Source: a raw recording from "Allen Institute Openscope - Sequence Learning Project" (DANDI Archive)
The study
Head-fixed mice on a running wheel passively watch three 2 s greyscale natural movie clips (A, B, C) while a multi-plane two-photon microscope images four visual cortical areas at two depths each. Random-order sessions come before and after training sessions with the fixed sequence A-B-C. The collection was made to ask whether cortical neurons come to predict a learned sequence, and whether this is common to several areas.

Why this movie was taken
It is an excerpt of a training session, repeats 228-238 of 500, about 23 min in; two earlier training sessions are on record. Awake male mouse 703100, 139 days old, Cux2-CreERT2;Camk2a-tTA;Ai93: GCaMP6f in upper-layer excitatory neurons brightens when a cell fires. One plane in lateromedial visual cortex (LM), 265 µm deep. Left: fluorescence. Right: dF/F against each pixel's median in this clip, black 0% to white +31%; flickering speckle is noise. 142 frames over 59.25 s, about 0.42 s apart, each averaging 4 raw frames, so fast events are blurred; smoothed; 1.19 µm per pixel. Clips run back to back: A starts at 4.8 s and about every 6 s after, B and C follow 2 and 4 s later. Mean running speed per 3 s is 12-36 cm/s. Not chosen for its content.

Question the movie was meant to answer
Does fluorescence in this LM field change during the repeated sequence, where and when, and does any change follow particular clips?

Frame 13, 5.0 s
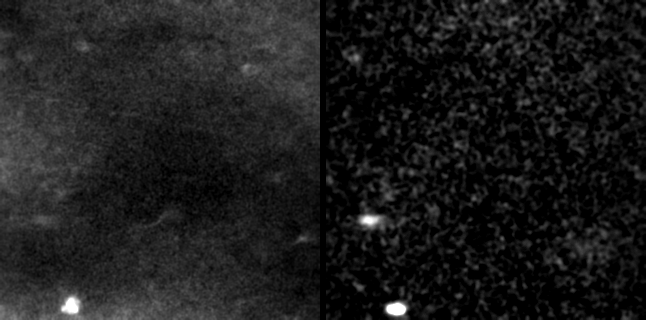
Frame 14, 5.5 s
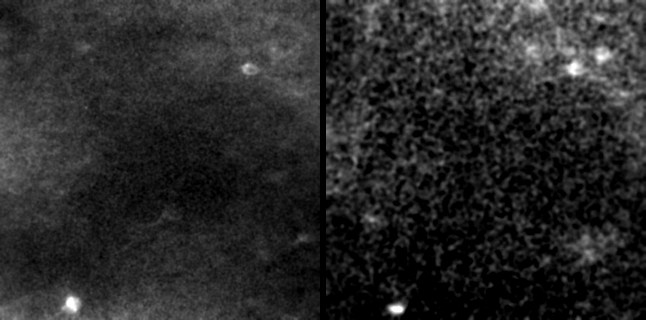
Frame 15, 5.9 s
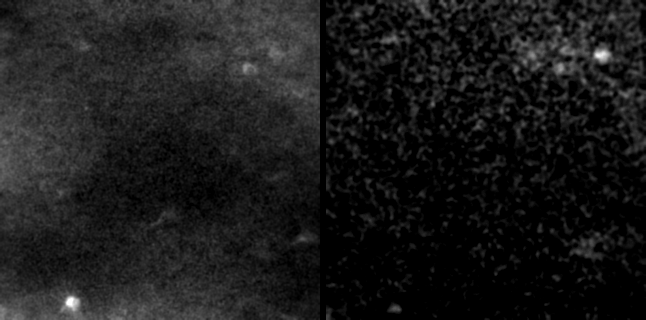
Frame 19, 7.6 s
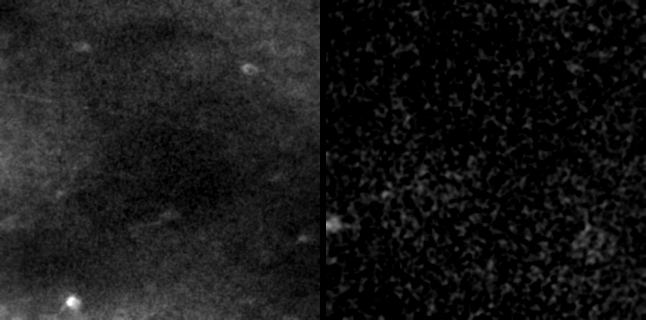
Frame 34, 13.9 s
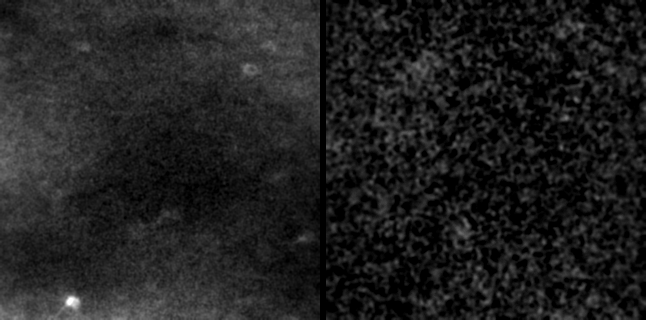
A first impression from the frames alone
Neuropil rises at every A onset, only in part of the plane, with several-fold variable gain. Seen: neuropil peaks within about a second of each A onset in full view, from about 1% to 8%, mostly around the ringed cell. The three largest (5.5, 35.3, 47.5 s) came when running was slowest. The notes report the same rise in random-order viewing, which favours a sensory response over learned prediction. Unexplained are the regional limit within one small LM field and the large gain changes for an identical movie. Inference: retinotopic or axon-patch input carries A's opening, and behavioural state scales it. Running modulation is known to vary between higher visual areas, but three large events are few.

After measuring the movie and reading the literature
One film clip tilts part of visual cortex
Whenever clip A began, the background glow in one small patch of one mouse's visual cortex tilted towards the same end of the patch (9 of 9 times here, 7 of 8 in random clip order on another day), but only two of the nine responses here were exceptionally large, and why is unknown.

Background fluorescence between cells comes largely from axons and dendrites too fine to resolve. In this LM plane it tilts each time clip A begins. The upper right rises by 2.8% on average, positive at 9 of 9 full repeats; the bottom third falls at 8 of 9. The core of the observation is therefore right.

Three details are not. There is no border, only a gradient. The 'three largest at slowest running' holds for peak level, but only two of the three are large once the baseline is subtracted. And several-fold gain means two events of nine: without them the spread is 0.23, below the 0.30 seen at B and C onsets.

The missing tests come first. No retinotopic map, clip frames, gaze, pupil or other repeats were available, so retinotopy is an inference and the cause of the two large events is unknown.

What can be tested favours a sensory response. In random order, in the same field, the tilt appears at 7 of 8 A onsets and not on average at B, C or grey; no shuffle of 20000 matched it. Maps agree between sessions at r=0.83-0.91. Tilts are a common mode of this field, so such r values are less remarkable than they look, but random onset sets reached them in at most 0.05% of draws. The signal begins climbing before A in fixed order, which looks like anticipation. In random order that climb follows the end of C, whether or not A comes next, and is absent when A follows B or grey (0 of 4). It belongs to C's end.

Could processing have produced this? Averaging four raw frames blurs onset timing by about 0.4 s and limits the lag estimate; it cannot make a clip-specific tilt. I used the fluorescence panel, not the dF/F display. Image movement does not match the maps, but slow axial movement was not measurable. The one-minute excerpt, 9 of 500 repeats, makes the gain claims weak.

Running is a lead only. A-map strength falls with speed in 3 of 3 sessions (rho about -0.5), none significant alone; jointly p=0.011, replicates alone p=0.036 or 0.06 depending on weights. Without its two large events this movie shows no relation (rho +0.07), and peak level does not replicate.

The nearest paper I opened, PMC7366664, shows reliable movie responses and retinotopic variation at widefield scale. What is left as new is one small-scale, repeatable example in one LM field of one mouse. No paper on this dataset was found.

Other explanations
1. Learned prediction of A. The top climbs before A in 9 of 9 (main) and 8 of 9 (135 d; the ninth is 0.0). But in random order the climb follows the end of C whatever comes next: C then non-A 1.0, 1.8, 0.9, 1.5%; C then A 2.9, 0.9, 0.1%; B or grey then A 0 of 4 positive. So the early climb belongs to C's end. About 4% as the main cause. Any effect of training itself is untested: no session before training was available.
2. Brain or focus movement. Against: gradients uncorrelated, and a displaced A onset (40.8 s) had the smallest response. Slow axial movement and movement within a 0.4 s average are untested. About 3% for the tilt, 12% as a contributor to the two large events, when the image was displaced by up to 0.5 px.
3. Monitor light leak. Against: opposite signs at the two ends of the field. About 2%.
4. Glow of the active upper-right cell. Against: upper boxes away from it rise 6.4 and 5.4% in the two large events. It adds locally; about 3% as main cause.
5. Spontaneous fluctuations added to a fixed response. Fits 7 of 9 repeats here and the other two sessions (p=0.07, 0.25); the two large repeats could be rare spontaneous or arousal events. Not excluded.
6. Gaze shifts changing what part of A falls on this field. Not testable.

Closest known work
Nearest: PMC7366664 (opened, passages): single widefield pixels respond reliably to repeated natural movies, and motion responses vary along the retinotopic map within areas. Differs: mesoscale. Left as new: only a repeatable clip-specific neuropil tilt inside one ~380 µm LM two-photon field, over 8 days, in one mouse.
PMC5519560 (opened, passages): V1 neuropil patches respond more reliably than cells and share broad state-dependent fluctuations; V1, gratings, 200-250 µm windows.
PMC5218535 (opened, passages): each area, including LM, contains one retinotopic map; no natural-movie test in the passages read.
PMC8967903 (opened, passages): speed correlations vary by area and are often negative in AM, PM and RL; cells, not neuropil, and does not directly predict a negative effect in LM.
PMC8397750 (opened, passages): V1 natural-movie episodes keep their timing and vary in gain across weeks; cells.
PMC10849505 (abstract only): V1 sequence learning.

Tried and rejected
- Peak level against speed: rho -0.96 here (p=3e-5), but chosen post hoc; response size gives -0.65 to -0.68; replicates +0.32 and -0.33.
- Dropping the two large events: rho -0.36 (upper-right size) and +0.07 (A-map strength).
- My first noise comparison used random times outside A and put other-session gain spread at background level (0.34 v 0.34, 0.45 v 0.49). With other-session weights and B/C onsets it is 0.30 v 0.20 (p=0.07) and 0.39 v 0.33 (p=0.25); the second is the fairer test.
- Cross-session r alone overstates the case: null 95th percentile 0.64-0.76.
- Left-right tilt: no A signal (p=0.83).
- Random-order B and C maps: not repeatable (mean r 0.14, 0.13; n=5, 7).
- Raw scan timing (about 0.1 s a frame): too short for the 0.5 s lag, though not for the 0.1 s lag at 135 d.
- Gradient, shift, brightness and saturation checks: none explains the tilt.

